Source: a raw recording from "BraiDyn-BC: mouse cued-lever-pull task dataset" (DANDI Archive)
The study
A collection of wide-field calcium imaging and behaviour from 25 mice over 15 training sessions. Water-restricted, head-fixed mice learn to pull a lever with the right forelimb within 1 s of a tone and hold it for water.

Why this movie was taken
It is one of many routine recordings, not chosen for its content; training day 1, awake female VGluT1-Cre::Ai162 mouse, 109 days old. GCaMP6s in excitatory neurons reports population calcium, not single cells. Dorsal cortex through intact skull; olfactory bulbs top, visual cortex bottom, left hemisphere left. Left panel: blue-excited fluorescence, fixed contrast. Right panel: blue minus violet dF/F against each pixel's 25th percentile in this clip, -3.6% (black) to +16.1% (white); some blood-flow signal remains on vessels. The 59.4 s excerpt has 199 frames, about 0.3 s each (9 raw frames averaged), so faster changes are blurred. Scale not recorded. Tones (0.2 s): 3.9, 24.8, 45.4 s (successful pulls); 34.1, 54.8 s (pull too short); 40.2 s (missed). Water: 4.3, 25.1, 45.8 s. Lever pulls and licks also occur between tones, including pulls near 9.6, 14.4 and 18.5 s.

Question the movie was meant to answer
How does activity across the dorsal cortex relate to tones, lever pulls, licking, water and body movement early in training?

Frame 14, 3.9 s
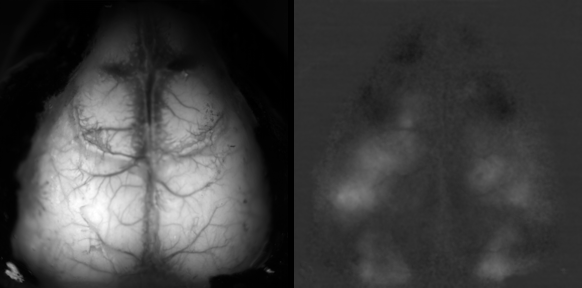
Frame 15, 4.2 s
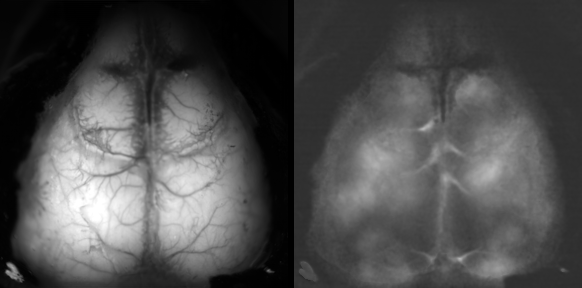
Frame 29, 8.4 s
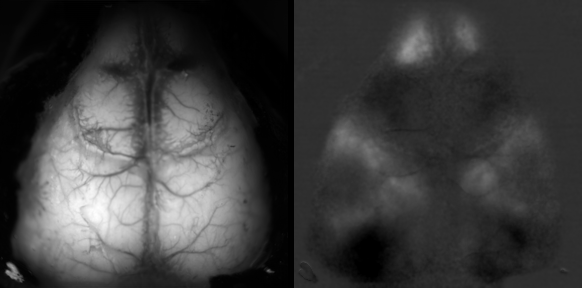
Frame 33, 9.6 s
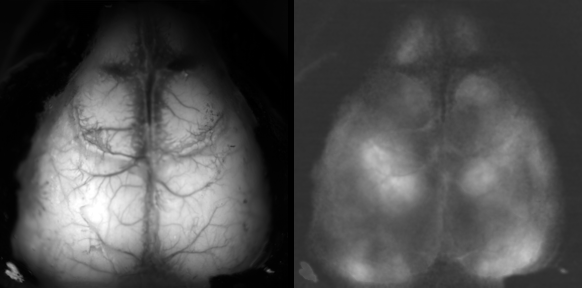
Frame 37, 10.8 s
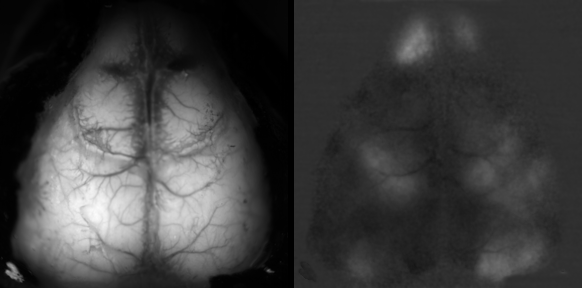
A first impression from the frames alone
Retrosplenial engagement at the tone may mark trials in which the forelimb responds late. Seen: retrosplenial strips stand out at or around the tone in all three unsuccessful trials (33.9 s; 40.5 s; 54.3-54.9 s). They are absent at 3.9 s and are not distinct from the diffuse rise at 25.2 and 45.6 s in the rewarded trials. From the given event times, licking starts 0.1-0.3 s after every tone. Pulls start about 0.2-0.4 s after rewarded tones, but about 0.8-1.0 s after the unsuccessful ones. Inference: the mouse detects the tone with its mouth in either state, but the limb action may be slower when cortex is in the medial, between-movement state. Limits: six trials only. The 45.0 s strips precede a success, so any link would have to depend on the strips lasting to the tone. The visual state does not sort the trials.

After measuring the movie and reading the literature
Midline cortex strips do not mark late responses
Two strips of cortex beside the brain's midline do stand out at some tones in this mouse, but over 24 trials in five short clips the strip-versus-limb contrast was at least as common before successful pulls as before failed ones and did not track how late the pull was.

The decisive test, hundreds of trials at 30 Hz with licking, load and pupil controls, could not be run here. The tests that could be run, on 24 trials from five one-minute clips of four mice, came out against the first reader's idea that a retrosplenial state at the tone marks a slow forelimb.

The strips themselves are real: bilateral, lateral to a darker midline, and vivid around 40.2 s and 54 s. A similar medial-versus-limb pattern appears in six of six movies, including this mouse at rest, although that map removed the global signal, which favours opposition. Without that step, limb cortex falls from 7.03 to 0.21% when the mouse is quiet while retrosplenial signal changes little. The contrast is therefore largely quiet limb cortex.

The sorting of trials is weak. At 34.1 s limb cortex was as active as retrosplenial cortex, and two of three successes had higher contrast than that failure. The pull there began 0.5 s after the tone, not 0.8-1.0 s. The direction in this clip does favour the reader, in all 24 region choices, as does retrosplenial level against latency (rho 0.83, p 0.059), but six trials cannot establish it.

In the four other task movies contrast was higher before successes (p 0.018, 18 trials). Taking the clip's weakest unsuccessful tone as threshold, 10 of 12 successes and 6 of 12 failures or misses were in the 'medial' state (values). Among tones more than 2 s after movement, outcome made no difference (0.06 z, p 0.84) and contrast did not track latency (rho 0.18, p 0.40).

The likely reason is inferred. A pull between tones postpones the next tone by 3-4 s, so tones usually arrive in lulls, when contrast is above average in 85-100% of task-movie frames (57% at rest). Excerpting six tones, averaging nine frames and a per-clip baseline all make chance sorting easier.

Some results go the other way. Pooling this mouse's two clips, retrosplenial minus whole-cortex signal at the tone correlates with latency (rho 0.62, p 0.041, 11 trials). Over all trials the raw pre-tone retrosplenial level does too (rho 0.52, p 0.013), but so does the whole cortex (0.52, p 0.028), and neither separates success from failure. These are post hoc leads among 48 latency tests.

The source passages read do not report this. The nearest paper read in full text links low-frequency pre-stimulus power to misses and reaction time, with a weaker role for retrosplenial cortex; a preprint available only as an abstract links cue-time phase of a resting mode to lever responses. Nothing new is established here.

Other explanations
1) A medial-over-limb state delays the limb response (the reader's claim): about 5%. For: direction in the main clip and same-mouse trends. Against: no pooled relation (24 trials), reversed outcome difference elsewhere, 10 of 12 successes also in that state.
2) Higher pre-tone calcium level, not contrast, goes with slower pulls: about 10%. For: raw pre-tone RSC level vs latency rho 0.52, within-movie p 0.013 (24 trials); 0.53, p 0.021 in quiet tones (n=20); 0.46-0.57 with any movie dropped; 0.57 in pre-tone and 0.58 in tone frames when the three no-pull misses are dropped. Against: whole-cortex mean does the same (0.52, p 0.028) and limb nearly (0.45, p 0.061), so it is not RSC-specific; no outcome difference (S-F 0.09, p 0.80); tone-frame rho 0.33, p 0.11 over all 24; found after looking, among 48 latency tests. A partial correlation controlling whole-cortex level was not run.
3) Vein or blood-flow artefact as sole cause: about 3%. RSC and the vein region covary (r 0.82-0.97), partly because they adjoin; the contrast does not (r -0.29 to 0.13), and the strips lie lateral to a darker midline. The violet channel is not shown separately, so residual blood flow is untested.
4) Averaging and display: about 2%. Nine-frame averaging mixes pre- and post-tone signal in tone frames; pre-tone frames give the same null for contrast. The 25th-percentile baseline is set per 60 s clip and z-scores depend on how much the mouse moved in that excerpt, so comparisons across movies are approximate; permutations were within movie. Excerpting to six tones is what made an apparent sorting possible.

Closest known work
Nearest with full text: PMC7758730 (opened): wide-field imaging; less low-frequency pre-stimulus power precedes choices rather than misses and faster reactions, globally, strongest in somatosensory cortex and weaker in RSC. Same question, different measure, no special RSC role.
PMC13738511 / PMC13746218 (opened; abstract only): in mice, the phase at a randomly timed cue of a rotational mode found at rest predicts whether the animal pulls the lever. Same idea of ongoing state at the cue; differs in measure (phase, response or not); the abstract names no RSC, latency or dataset.
PMC6510533 (opened): bilateral ongoing fluctuations, stronger near the midline, do not affect detection behaviour (tested with area PM); consistent with the null here.
PMC9671502 (opened): self-initiated lever pulls decoded seconds ahead, limb cortex generally most informative, RSC among areas tested; no cue.
PMC13313688 (opened): RSC in context-dependent licking; whisker cue.
PMC11116703 (opened): RSC components dominate in deep anaesthesia; loose parallel.
Left as new: nothing established; only the untested lead in rival 2.

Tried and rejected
First ROI placement used a midline from mirror-matching the fluorescence image and sat several pixels off in some movies; replaced by midlines set from the functional mirror axis and dark sinus; signs unchanged. The 'since last movement' column of a check counted events just after the tone; a check uses the value from a check for trials, while its quiet-frame fractions keep the stricter 0.3 s look-ahead. Twelve RSC ROI sizes times two frame choices gave the same signs. Latencies were capped at 1.2 s, affecting four misses (three in #54 with no pull before the next tone or at all in time, one on day 14 at 1.9 s). Two trials with latency 0.0 (other3 3.8 s, other5 55.3 s) are probably anticipatory; dropping them left the other-movie difference opposite to the claim. Not run: raw-rate timing, pupil or load covariates, violet channel alone, RSC-limb correlation without global-signal removal, partial correlation of RSC level given whole-cortex level.

